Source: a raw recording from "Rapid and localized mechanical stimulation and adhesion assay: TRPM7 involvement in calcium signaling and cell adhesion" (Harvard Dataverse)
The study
The authors vibrate the soft gel beside single human umbilical vein endothelial cells (HUVECs) with a glass probe and record intracellular calcium. One series varies the gel coating; another compares TRPM7 siRNA with non-targeting siRNA.

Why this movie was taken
It is one of many recordings, here from the full-coating control: 20 kPa polyacrylamide, Sulfo-SANPAH-activated and fibronectin-coated, no siRNA, 37 °C. Left: DIC. Right: same field, YPet/ECFP ratio of the Cameleon sensor (higher = more calcium), log scale: blue ≤1.5, cyan 2.0, green 2.7, yellow 3.7, red ≥5. Brightness follows sensor fluorescence; colour in dim areas is unreliable. 40x widefield, about 0.4 µm per pixel (inferred). 17 unevenly spaced frames at 0, 30, 60, 90, 120, 241, 246, 256, 266, 276, 286, 296, 306, 316, 346, 376 and 406 s. The stimulus falls in the gap between frames 5 and 6: probe set about 6 µm from the cell edge, vibrated briefly (about 207 Hz), lifted. Vibration is not filmed and probe position is not logged. Channels were smoothed, background-subtracted and aligned; no bleach or drift correction.

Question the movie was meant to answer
Does the calcium ratio differ before and after the vibration and, if so, where and with what time course?

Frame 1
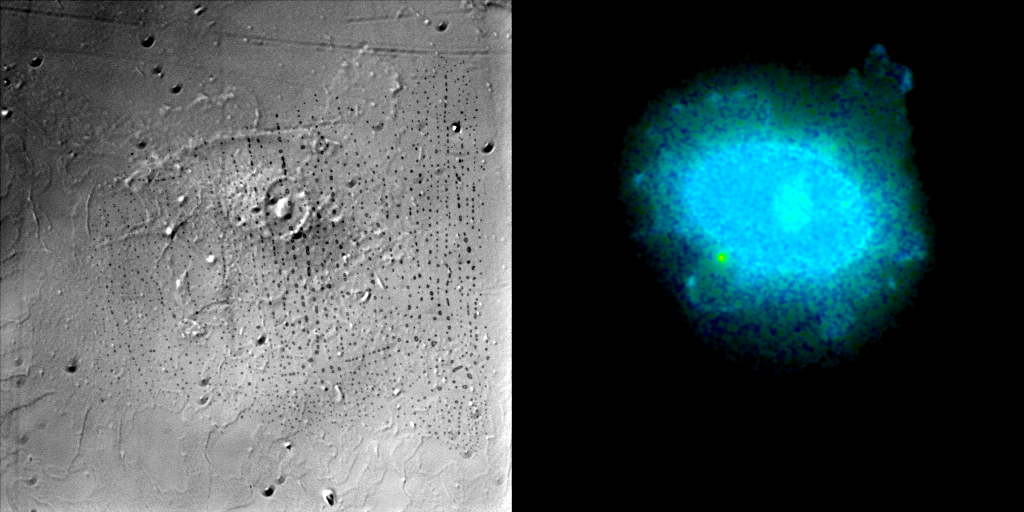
A single endothelial cell sits at rest, spread flat on a soft fibronectin-coated gel that its integrins grip and link to the actin cytoskeleton. In resting endothelial cells generally, membrane and ER pumps hold cytosolic calcium near 100 nM, far below the levels outside the cell and in the ER. Opening channels at either membrane therefore raises it within seconds. The experiment asks whether shaking the gel beside the cell, and so presumably pulling on its adhesions, opens such a path. TRPM7, targeted elsewhere in the study, is one candidate entry route. Cameleon reports the answer, because calcium binding folds it and raises the YPet/ECFP ratio.

Before stimulation, calcium looks low and nearly uniform, with a ratio just under 2 across the thick cell body and no wave or hot edge. The thin surrounding lamella holds too little sensor to read reliably. A round patch of slightly higher ratio coincides with the nucleus, visible in DIC as a ring around a prominent nucleolus; sensor behaviour or optics could explain so small an offset as well as calcium. One high-ratio speck matches a refractile granule in DIC, so it is probably autofluorescence or aggregated sensor. The next frames must show whether this baseline is stable.

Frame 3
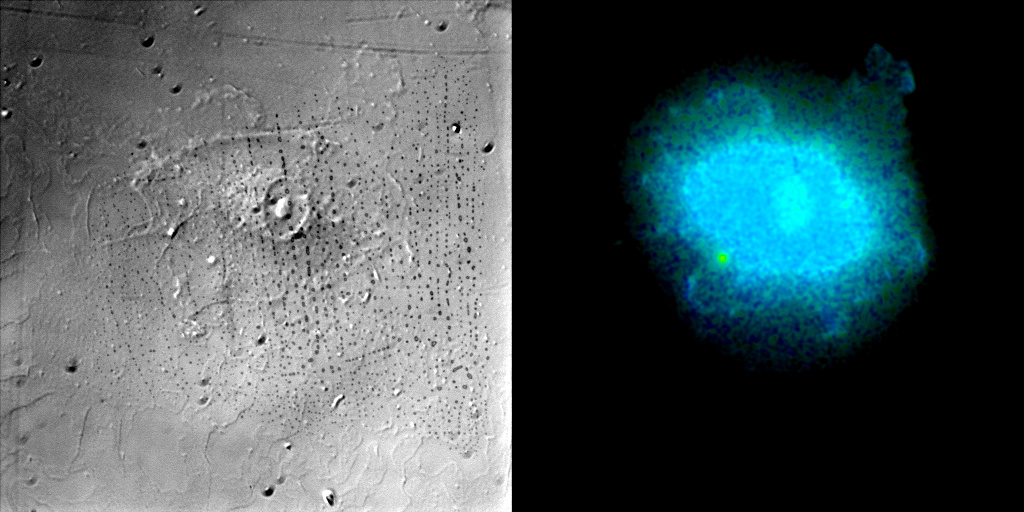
The cell is holding its calcium steady while its edge keeps remodelling. Across three baseline frames (spanning 60 s by the acquisition schedule), the ratio in the thick cell body stays just under 2, with no wave or local rise. Pumps and leaks therefore appear balanced, although a spike of a few seconds could fall unseen between frames 30 s apart.

The periphery is more active. In DIC, curved folds change shape along the upper and right margins, and a rounded lobe and a thin rim become clearer in the sensor image at matching places. These are probably membrane ruffles, driven in other cells by actin polymerisation. They look brighter most likely because folded membrane encloses more sensor-filled cytoplasm, so they are not evidence of local calcium entry.

The nuclear offset persists without growing, which fits a standing difference or optics better than a calcium transient. The high-ratio speck also stays put and unchanged, supporting autofluorescence or aggregated sensor.

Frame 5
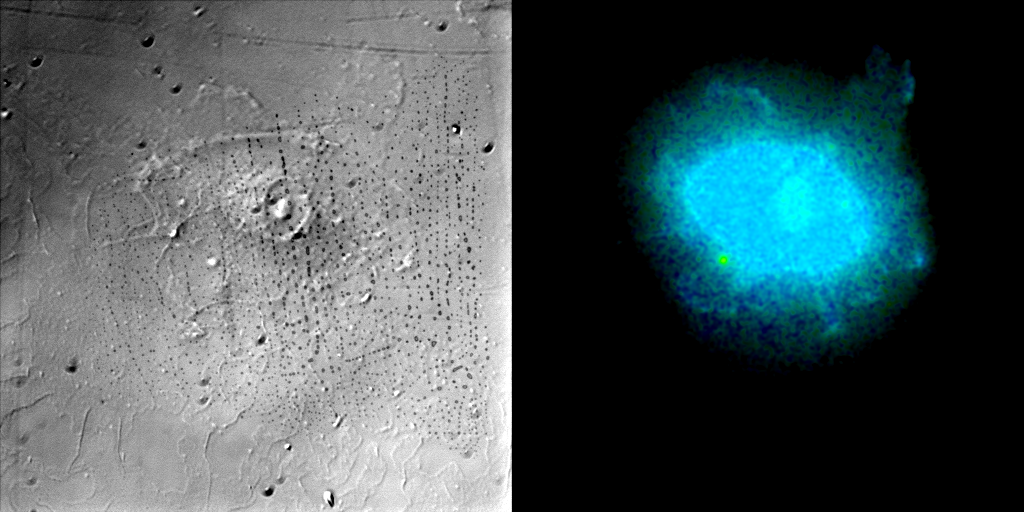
The cell completes its baseline without a calcium rise: this is the fifth and last frame before stimulation (120 s on the acquisition schedule). The thick cell body is still just under 2, and its small shifts are no larger than the flicker between frames. Pump–leak balance has therefore held at every sampled point for two minutes. The slight nuclear offset and the high-ratio speck persist, again unlike a transient.

The edge keeps remodelling against this flat calcium level. The rounded lobe at the upper right fades mostly in the last 30 s, leaving a thin outer strip, while the arc on the upper margin sharpens. A fold at the lower left, seen in both DIC and sensor fluorescence, had faded earlier. These folds are probably ruffles collapsing and re-forming as actin turns over, with no sign that they need a cell-wide calcium rise.

A clear rise in the cell body after the vibration would stand out from this baseline, though timing alone would not identify its source.

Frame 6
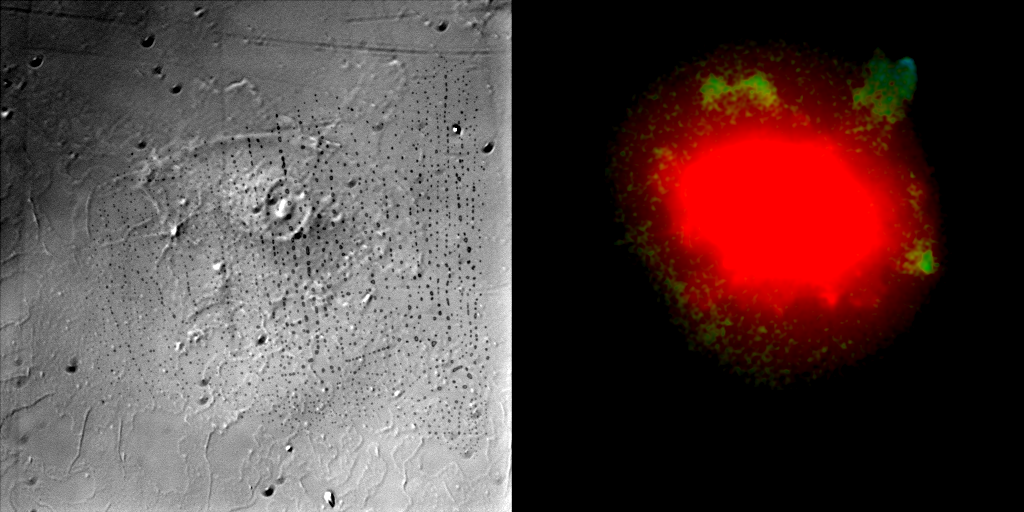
The cell has flooded its cytosol with calcium. Across the gap containing the vibration (120 to 241 s on the acquisition schedule), the Cameleon ratio in the thick body goes from just over 1.9 to 5 or above, far beyond baseline flicker. Influx or release has clearly outrun the pumps. The rise began unseen and already fills the body, so its starting point and any wave are lost. The scale is saturated, hiding the peak and the nuclear offset.

In an earlier study of HUVECs on vibrated gels, removing external calcium abolished most responses, and blocking PLC or emptying the ER left mainly local ones, so entry amplified by IP3-driven release is the likely route (PMC3203865). This frame cannot show it, or say whether TRPM7 takes part. A membrane tear is another possibility, though the cell keeps its sensor and spread shape, arguing against gross rupture.

Probable ruffles at the upper margin and right edge read only about 3, and the upper-right lobe about 2 to 3, near rest at its tip. Equally dim lamella nearby already reads 5 or above, and moving ruffles read normally at baseline, so calcium is probably lower there. The lobe has refilled with sensor, so ruffling continues. In DIC, the granule has moved about 3 µm during the gap while the nucleus stayed in place.

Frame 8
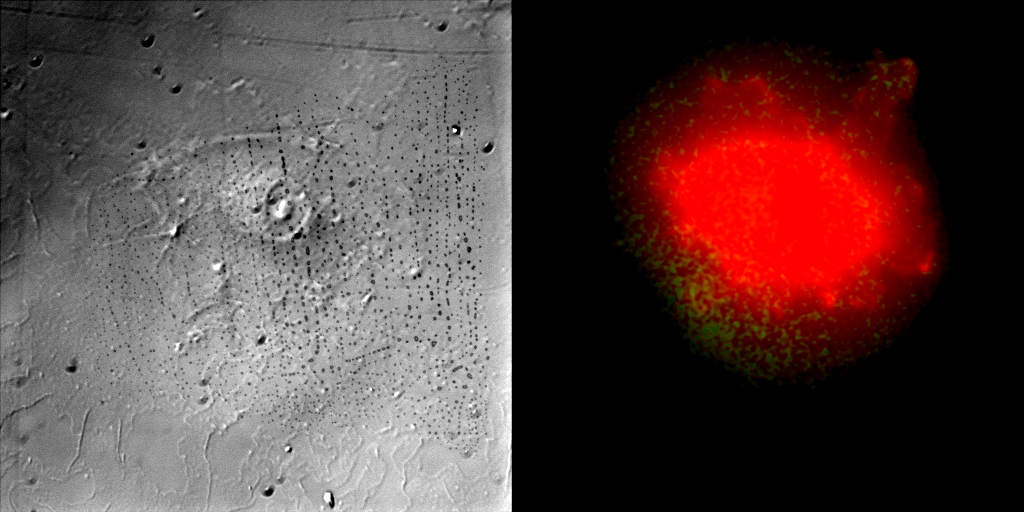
The cell's calcium has peaked in the body and is starting to fall, while its edge is only now catching up. Over this interval (241 to 256 s on the acquisition schedule), the probable ruffles at the upper margin and right edge reach about 5 or above within 5 s. The upper-right lobe climbs from about 3 to 4 and then to 5 or above by 256 s. That sequence favours calcium spreading from the body into thin folds; a narrow lobe some 20 µm long could plausibly take seconds to fill as its cytoplasm binds incoming calcium. Folds moving between channel exposures could contribute, but similar movement did not lower the ratio at baseline. If the lag is diffusive, the rise probably began shortly before 241 s.

By 256 s the cytoplasm shows a mottle of values just under saturation, as expected once pumps begin to outpace influx and release. The lower-left lamella leads, falling from nearly 5 to about 4.4 within 10 s, a larger deficit than it had at rest and not shared by equally dim lamella elsewhere. The nuclear region stays saturated, as its standing offset alone would produce. The cell's spread shape in DIC is unchanged, so it shows no calcium-driven contraction.

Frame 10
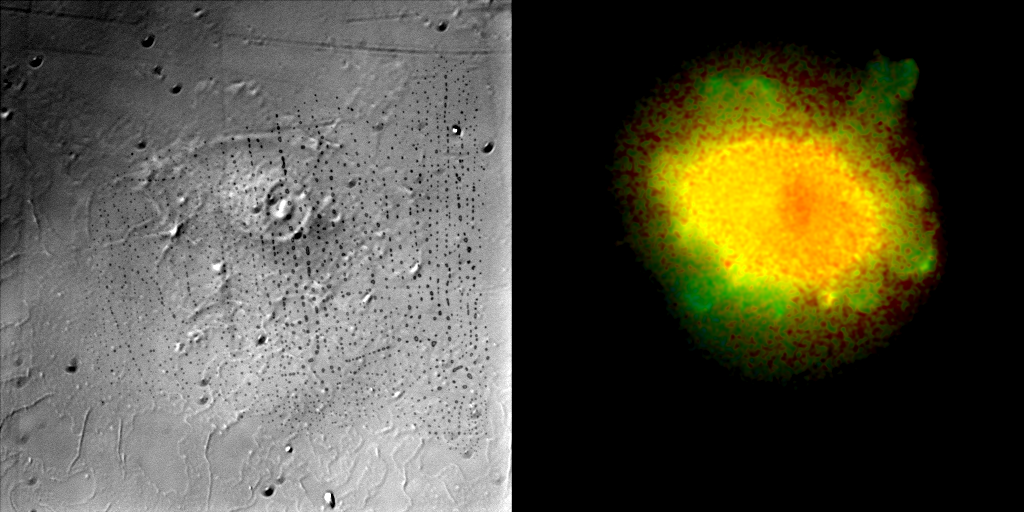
The cell is now clearing calcium faster than it enters or is released. Over 20 s (256 to 276 s on the acquisition schedule), Cameleon in the thick body drops from about saturation to roughly 4.6, then 3.9, still twice baseline. SERCA, the plasma-membrane pump and sodium–calcium exchange probably share this work: in rat cardiac endothelial cells, inhibiting any of the three slows recovery (PMC3348895). The movie cannot apportion it.

The fall is uneven. The ruffles, upper-right lobe and lower-left lamella reach about 3, as expected if thin cytoplasm has more pump-bearing membrane per volume. The ruffles and lobe read like the body at rest, so a standing deficit does not explain their early fall, and could not by itself produce their late rise.

The body's left side also clears ahead of its right, about 5% lower by 276 s against about 1% at rest. The nucleus stays highest, but only by the same 4–5% as before the stimulus, so it is clearing in step with the cytoplasm around it. The granule-associated speck re-emerges still high, beyond its pre-stimulus position. DIC shows no contraction.

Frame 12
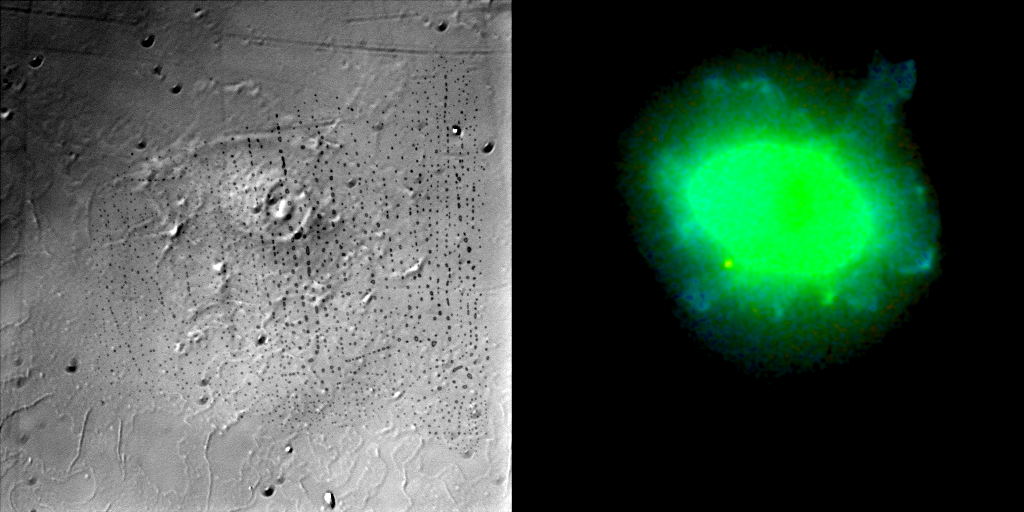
The cell is returning to rest quickly, with its pumps well ahead of any remaining influx or release. Over 20 s (276 to 296 s on the acquisition schedule), Cameleon in the thick body falls from about 3.9 to 3.1, then 2.5, so the excess over baseline halves in about 13 s, then about 9 s. The quickening need not mean the pumps sped up: near saturation the sensor compresses large calcium changes, and it is now leaving that range. Its own unbinding may also slow the apparent decay. No second rise or plateau has appeared.

The thin regions stay ahead, with the upper-right lobe near 2.1 and the ruffles at about 2.2. Inside the body the left side's lead first widens, to about 8% at 286 s, then narrows to 6%. That is the pattern of one side running a few seconds ahead through the steepest part of the fall, which uneven pumping, thickness or the earlier order of filling could each cause. The nucleus keeps the same 4–5% offset it had before stimulation, so no separate nuclear delay is visible. DIC still shows a spread cell without contraction, and this orderly recovery further argues against a lasting membrane tear.

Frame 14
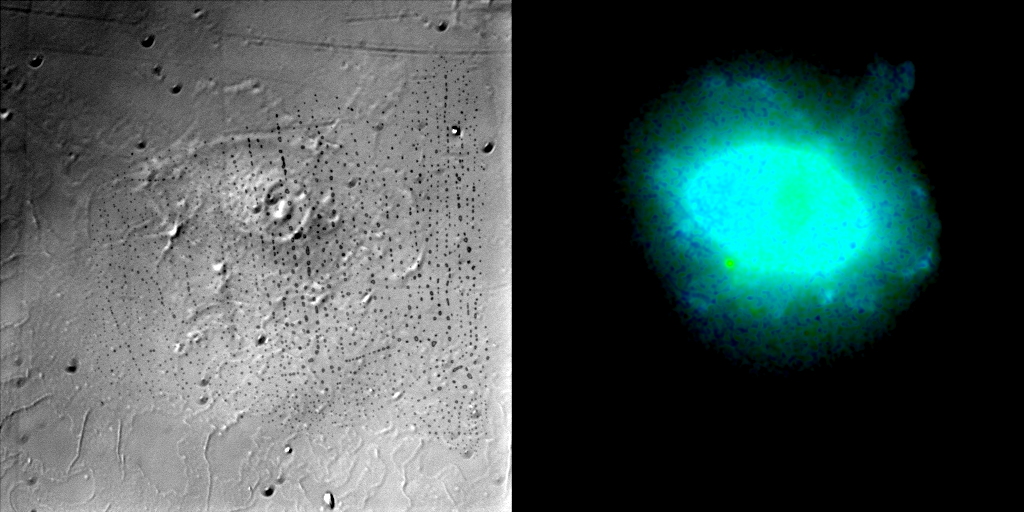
The cell has nearly restored resting calcium, and its clearance is slowing as the excess runs out. Over 20 s (296 to 316 s on the acquisition schedule), Cameleon in the thick body falls from about 2.5 to 2.2, then to about 2.05, still above its resting 1.92. The absolute drop shrinks with each step, while the remaining excess still halves every 9–10 s. That is what pumps should do as their calcium supply dwindles and the leak begins to balance them again. No plateau or new spike appears, so any sustained entry must be small.

The left side of the body again leads, already at about 2.0, and its lead over the right has shrunk to about 3%. The nucleus reads about 2.2, still the same proportion above its surroundings as before the stimulus. The granule speck falls with the cell, from about 3.3 to 2.9, so it probably mixes a fixed artefact with overlying calcium-sensing cytoplasm.

The upper-margin and right-edge folds persist, and in DIC the right-edge fold stretches into a thin curved rim. Their dimming is no greater than that of the cytoplasm around them and fits the sensor's YPet signal falling with calcium, so it does not show ruffles flattening.

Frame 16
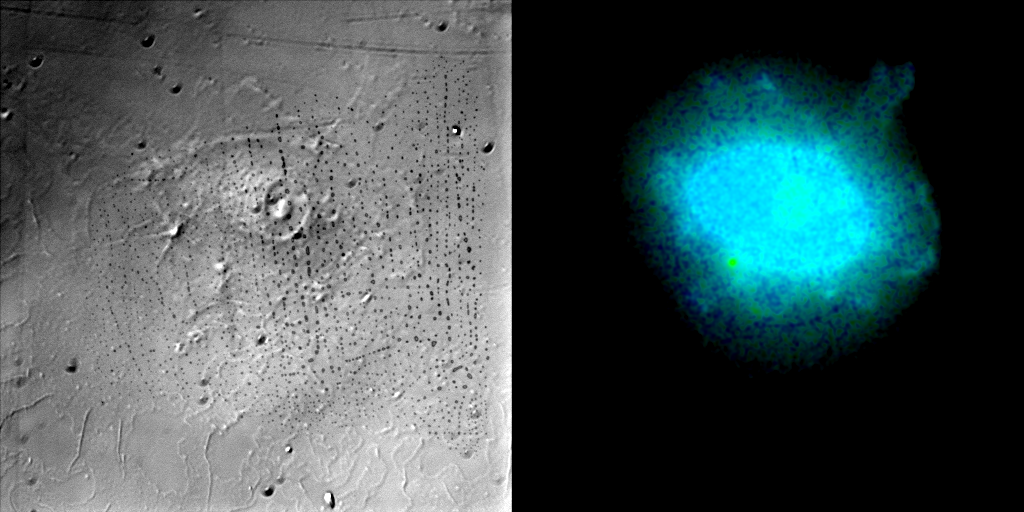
The cell has brought its cytosolic calcium almost back to rest, but the last few per cent clears slowly. Over 60 s (316 to 376 s on the acquisition schedule), Cameleon in the thick body falls from about 2.05 to 1.98 within the first 30 s, then only to 1.97. That is about 2–3% above its pre-stimulus 1.92, small but present across the whole body and several times the baseline flicker. The earlier halving time of about 10 s would have left almost nothing by 346 s, so a slower phase has taken over.

A little residual store-operated entry, or slow return of calcium taken up by mitochondria, could hold such a tail. An uncorrected shift in background or bleaching could mimic it. Any sustained entry is small beside the transient, and this does not identify the source of the rise. No second spike appears, though a brief one could fit between frames.

The small nuclear offset outlasts the transient at close to its original size, supporting a standing sensor or optical difference. The granule speck holds near 2.8. The edge folds keep changing shape, with a compact peak at the upper margin and a fading fold at the right edge, so ruffling continues as calcium settles.

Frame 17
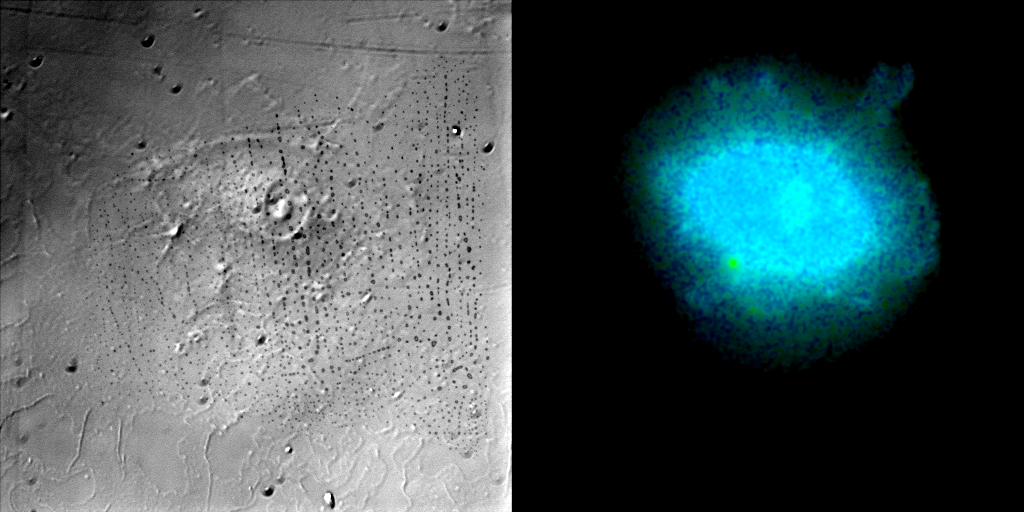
The cell completes its return to rest, with pumps and leak essentially balanced, in this last frame (376 to 406 s on the acquisition schedule). Cameleon in the thick body eases from 1.97 to 1.94, within about 1% of its pre-stimulus 1.92. The step is larger than baseline flicker and points toward the old level, so it fits the small residue finally clearing, although uncorrected bleaching could also lower the ratio. There is no undershoot. The faint nuclear offset and the granule speck persist. At the margins, the compact upper peak and right-edge rim fade while the upper-right lobe remains, so ruffles probably keep turning over without a cell-wide calcium rise.

The cell has thus made one large, reversible calcium transient. About 98% of the recordable rise had gone by 346 s, the rest drained over the following minute, and nothing repeated in the sampled frames. Its timing fits a response to the vibration, but a single cell without a sham trial cannot prove cause. With the onset unfilmed and the peak saturated, the starting site and the shares of channel entry and ER release remain open. Testing TRPM7 needs the siRNA comparison.

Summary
A HUVEC keeps cytosolic calcium low by balancing leak against pumps, and it grips its gel through adhesions that could pass strain to channels. On the acquisition schedule, Cameleon in the thick body stayed at about 1.92 from 0 to 120 s while probable ruffles remodelled the edge. By 241 s, after the unfilmed vibration, calcium had filled the body and the ratio was at or above 5. The probable ruffles read lower at first, then rose by 246–256 s. Clearance then outran entry and release: the body fell to about 3.9 at 276 s, 2.5 at 296 s and 2.05 at 316 s, its excess halving every 9–10 s after 286 s. The last 2–3% above baseline lingered at 346 and 376 s and had nearly gone by 406 s, with no second spike. In rat cardiac endothelial cells SERCA, the plasma-membrane pump and sodium–calcium exchange do this work (PMC3348895). The cell stayed spread, without visible contraction.

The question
Partly answered. The ratio clearly differs before and after vibration: about 1.92 in the first five frames, at or above 5 at 241 s, and within 3% of baseline from 346 s. The rise involves the whole body. The recovery is well sampled, from 256 to 346 s. The onset fell in the gap, saturation hides the peak, and the probe position is unknown, so neither the starting site nor any wave direction can be given. Three other coated cells recorded the same way also rose after the gap, two of them visibly from one side or end, while one uncoated cell gave only a small, mainly local rise. That supports a response to vibration. But one of those coated cells also showed a local rise before its stimulus, so a spontaneous transient cannot be excluded without a sham trial. Entry cannot be separated from ER release here; in an earlier HUVEC study both were needed for a full response (PMC3203865).

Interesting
First, thin regions rose late and fell early. The upper-right lobe was near rest at 241 s and full only at 256 s, although equally dim lamella was already high and the lobe read normally at rest. Slow filling of thin folds from the body is likely (moderate confidence). Faster imaging with an unsaturated, lower-affinity sensor, begun before the stimulus, would test it.

Second, clearance had an order. The margins and the body's left side ran roughly 3–4 s ahead of the nuclear and right-central region, a lead that grew mid-recovery and then vanished. The nucleus kept the same 4–5% offset throughout, so that offset is probably a standing sensor or optical difference, and the nucleus cleared with the cytoplasm around it, as in HeLa cells (PMC8467696). Cell thickness, uneven pumps or order of filling could set the pattern (moderate confidence that the order is real, low on cause). Pump inhibitors and a volume marker would test it.

Third, the high-ratio granule moved. It shifted about 1 µm during the baseline, then about 3 µm between 120 and 241 s, in both DIC and sensor images, while the nucleus barely moved; it then held nearly still until 316 s and crept about 1 µm more by 406 s. It could be a vesicle carried by motors or actin flow. The movement is fairly certain; a link to calcium or vibration is a guess. Organelle markers, sham trials and calcium chelation would test it.

